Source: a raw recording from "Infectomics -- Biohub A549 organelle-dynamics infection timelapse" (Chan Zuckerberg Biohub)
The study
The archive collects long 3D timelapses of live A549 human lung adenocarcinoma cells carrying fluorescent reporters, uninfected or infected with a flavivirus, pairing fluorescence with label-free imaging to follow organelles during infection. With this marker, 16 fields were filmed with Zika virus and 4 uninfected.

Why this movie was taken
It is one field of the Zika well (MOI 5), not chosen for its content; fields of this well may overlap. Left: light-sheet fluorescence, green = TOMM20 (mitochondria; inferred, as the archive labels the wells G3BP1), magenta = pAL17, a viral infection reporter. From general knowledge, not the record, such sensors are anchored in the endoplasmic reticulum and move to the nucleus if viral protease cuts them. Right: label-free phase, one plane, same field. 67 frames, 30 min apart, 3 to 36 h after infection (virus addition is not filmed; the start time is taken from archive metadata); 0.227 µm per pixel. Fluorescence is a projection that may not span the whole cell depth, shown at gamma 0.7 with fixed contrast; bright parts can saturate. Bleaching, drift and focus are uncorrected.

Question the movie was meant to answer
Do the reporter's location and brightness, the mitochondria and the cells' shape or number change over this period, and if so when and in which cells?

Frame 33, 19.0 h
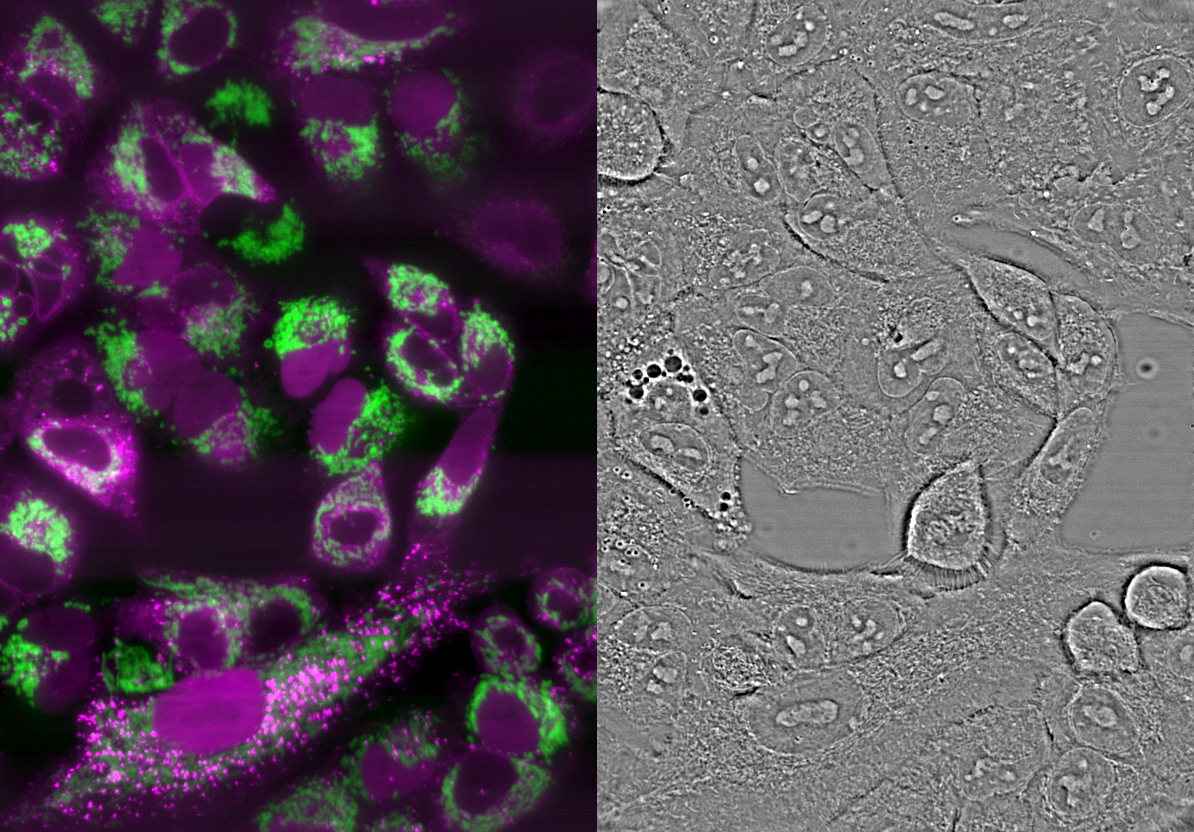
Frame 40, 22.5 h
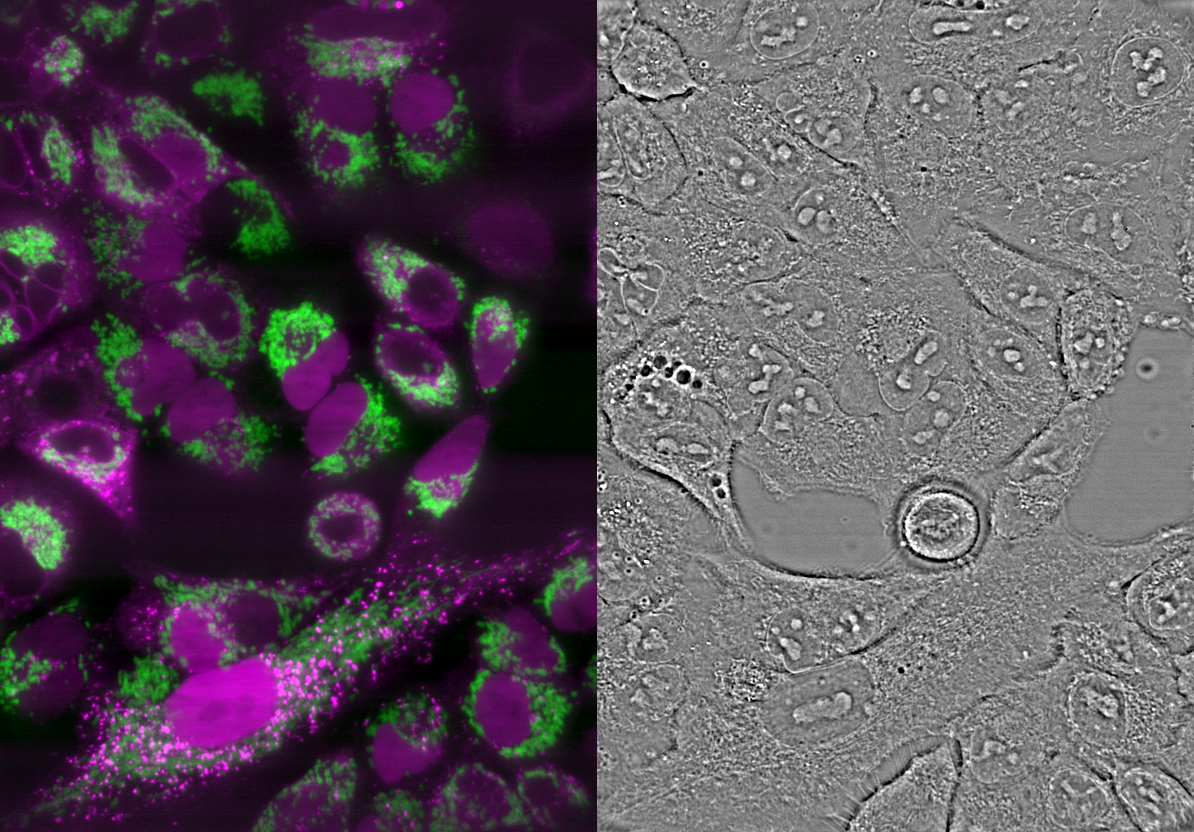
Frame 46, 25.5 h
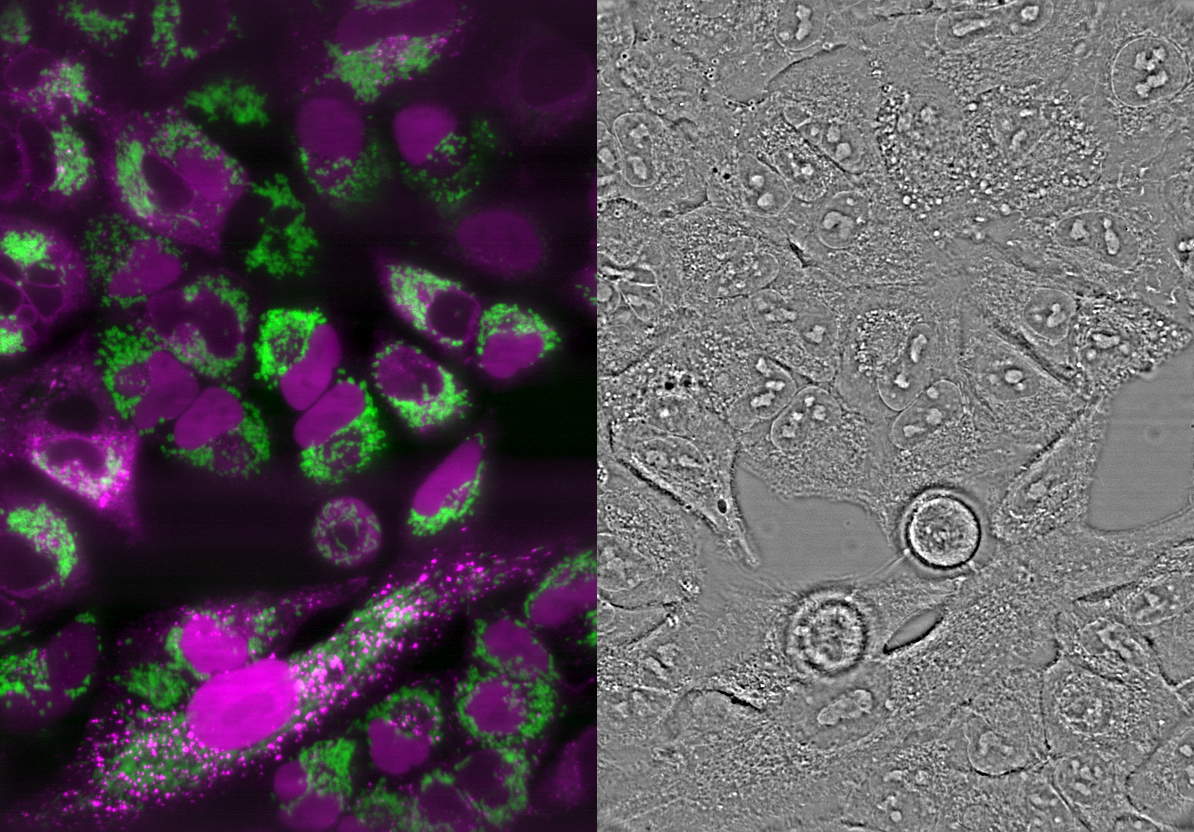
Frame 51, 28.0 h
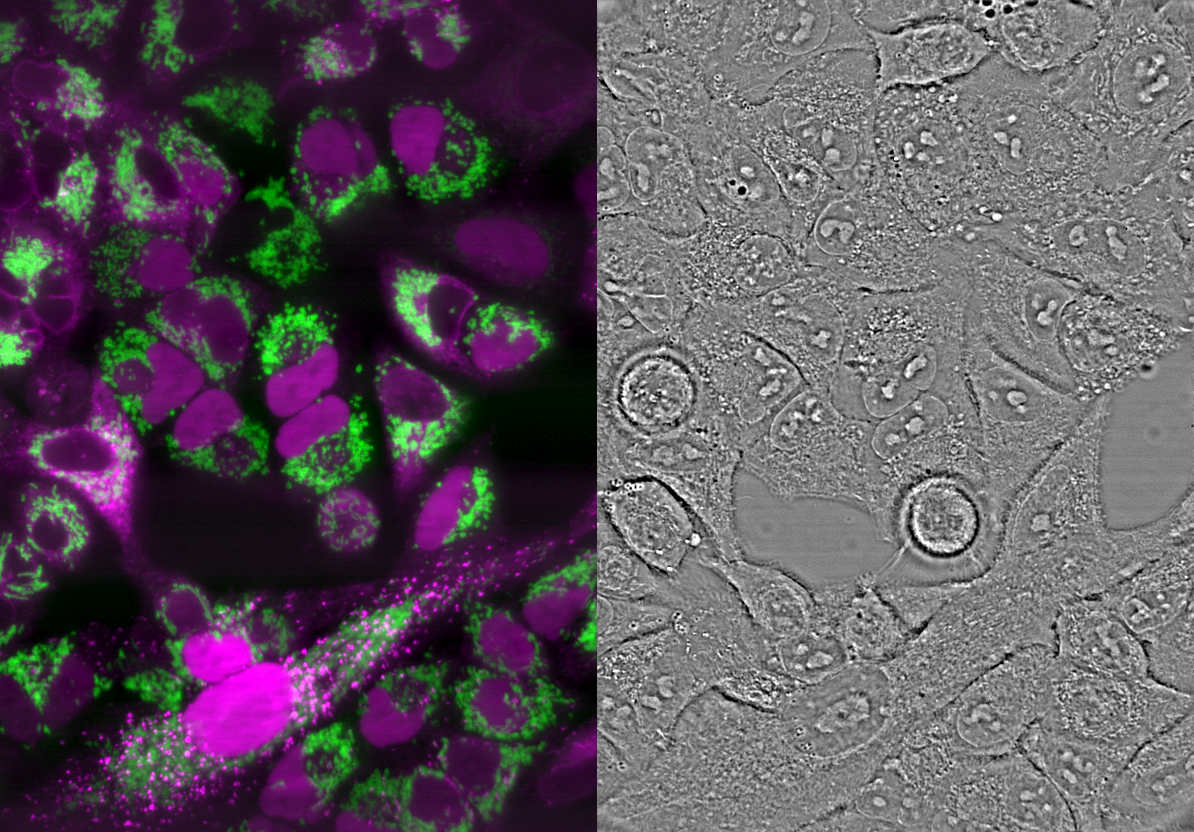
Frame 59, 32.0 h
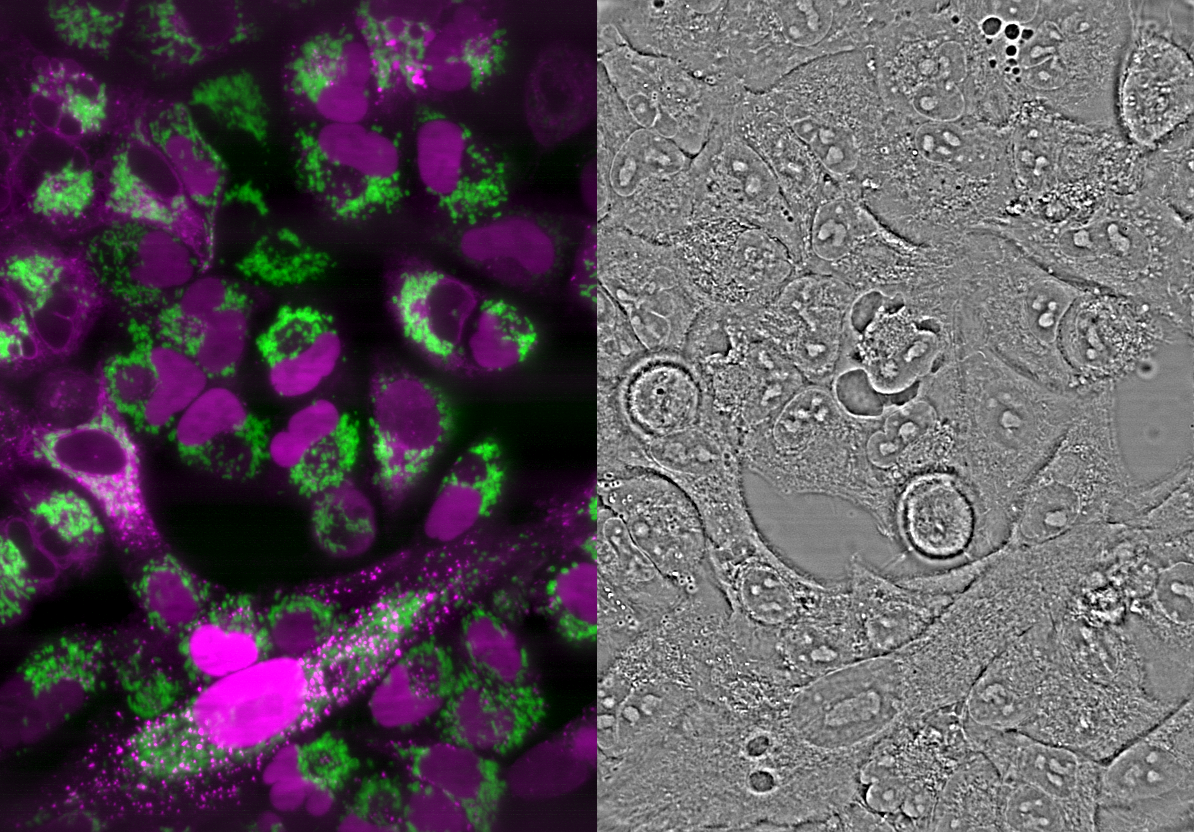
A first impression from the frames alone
Filled-nucleus cells build a mitochondria-free compartment that dents the nucleus. In several cells with filled nuclei, mitochondria retreat into a ring around a clear, round zone on one side of the nucleus. The zone persists for more than 10 h and the facing nuclear surface becomes notched, then crescent-shaped in the upper central cell. In other A549 work, Zika replication vesicles gather on one side of the nucleus within a vimentin cage (PMC13288479), so this may be a label-free sign of that compartment. It would allow the compartment's growth and the nuclear bending to be timed in the same living cell. Identity is inferred because ER, vimentin and virus are unlabelled.

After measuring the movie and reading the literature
Zika cells clear mitochondria from a nucleus-side zone
In five chosen cells of one Zika-infected field, mitochondria surrounded a mitochondria-poor patch about 4-7 micrometres wide beside the nucleus, and in three of the five the nucleus was clearly dented towards it, but similar patches also occur in some uninfected cells, so the patch cannot yet be called a sign of the virus.

Two tests that the claim needs are missing or unfavourable. No stain identifies the zone, and the comparison with uninfected cells does not separate them: by one rule, 7 of 12 hand-picked sites pass in two other infected fields and 6 of 15 in two uninfected fields (3 of 15 if reporter-dark centres, possibly nuclei, are removed). Sites were chosen by eye and unblinded, and automatic and blinded counting failed.

Zika gathers endoplasmic reticulum into a compartment beside the nucleus. In this field, five of five cells named by the first reader have a mitochondria-poor zone there, 2.0-3.4 um in half-maximum radius. It is not mitochondria-free: fragments remain inside, and phase shows granular contents. Formation was followed in one cell. The upper central cell has a disc-to-ring TOMM20 ratio near 1 until about 16 h, about 0.6 at 19-20.5 h and 0.17-0.42 from 22 to 36 h. Nuclear pAL17 rises from 9 h onward in that cell, so its rise starts before the zone, and drops in the last frame.

The dent is weaker than described. Three of five nuclei have a zone-facing concavity of at least 1.5 um; two do not clearly. Left A and lower right were notched when first cleanly outlined, without growth. Only the lower central nucleus deepens (0.5 to 2.5 um, frames 59-67, unevenly), while a fluid-filled gap opens and a round body presses in. The named upper central crescent is not confirmed: its bend at 36 h is equally deep on the far side.

Averaging is not a likely cause, since single frames show the zones. The projection may leave out part of the cell and could exaggerate one; single-plane phase argues against a wholly projected origin. Fixed contrast and bleaching cannot make a within-cell ratio fall.

The best reading is still the centrosomal Zika compartment (inference, about 50%), closely followed by the ordinary centrosome/Golgi area made visible as mitochondria fragment (about 40%). Reporter is higher in the zone than its half-ring in four of five cells but lower in one, and thickness could do this. Viral cause and pushing are untested.

Nearest opened papers are PMC13517270 (toroidal Zika compartment at the centrosome), PMC13288479 (one-sided clusters in A549, but mitochondria colocalised with West Nile vesicles) and PMC10754076 (live growth, larger areas). What is left as new is one timed cell. The record reports none of this.

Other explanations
1) Ordinary centrosome/Golgi area, present in uninfected A549 and made plainer as mitochondria fragment or retract: about 40%. For: uninfected sites pass (6 of 15, or 3 of 15), one equal to the infected ones with pAL17 puncta inside, and kidney-shaped control nuclei. Against: the upper central cell lacked the zone until about 17 h; most control sites are shallower.
2) Projection or focal-plane effect (mitochondria out of the projected depth, or a nuclear lobe beneath): about 5%. The projection may omit part of the cell, so a zone could be exaggerated; against it, single-plane phase shows a granular body with no nucleoli there.
3) Aggresome without viral membranes: about 5%; PMC13288479 treats aggresome and vesicle cluster as one site.
For the bending: neighbours or fluid-filled gaps, favoured for the upper cell's far side and not excluded for the lower cell; or nuclei already notched before the zone, not excluded for left A and lower right.

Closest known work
Nearest opened: PMC13517270 (passages): Zika compartment next to the nucleus, toroidal around the centrosome, recruiting ER and Golgi; 96% toroidal for MR766, not consistently so for PRVABC59. Same place and shape; differs: SNB-19/HEK293T; a search for mitochond, kidney, indent, deform, crescent found no match.
PMC13288479 (opened at passages): A549, one-sided Zika and West Nile vesicle clusters at the centrosome with a vimentin cage by 30 h. Same cell line and timing; differs: fixed, and in West Nile infection mitochondria 'condensed and colocalized' with the vesicles, which goes against exclusion, though it adds that mitochondria concentrate around aggresomes.
PMC10754076 (opened at passages): live Zika ER clusters converge into perinuclear compartments of 50-300 um2; differs: ER reporter, no mitochondria or nuclear shape in the passages read. Our discs are about 13-36 um2 at half maximum, smaller.
PMC2593798 (abstract only): huntingtin aggregates indent the nucleus. PMC8435300, PMC12968617 (abstracts only): Zika factories; vimentin cage. PMC10766649 (opened): no match for nuclear deformation.
Left as new: only a live timing of mitochondrial exclusion in one cell.

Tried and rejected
Automatic nuclear tracking with zone search: circles landed in empty background, nuclei were cut or merged; discarded. Shuffled tiles: resolution too low, no score taken. Ring detector: mostly nuclei; counts overlap between infected (137-198 at frames 54-60) and uninfected (151-167); not evidence either way because it fails its own purpose. Outlines that merged or failed in a check (left A frame 40, upper 66; lower 53 and 66 and left A 47 gave no outline) not used. Split mask of upper central frame 67 in a check replaced by a check. A check was a script error. In the first version of this report I named one matching uninfected cell; applying the rule evenly gives up to six sites.

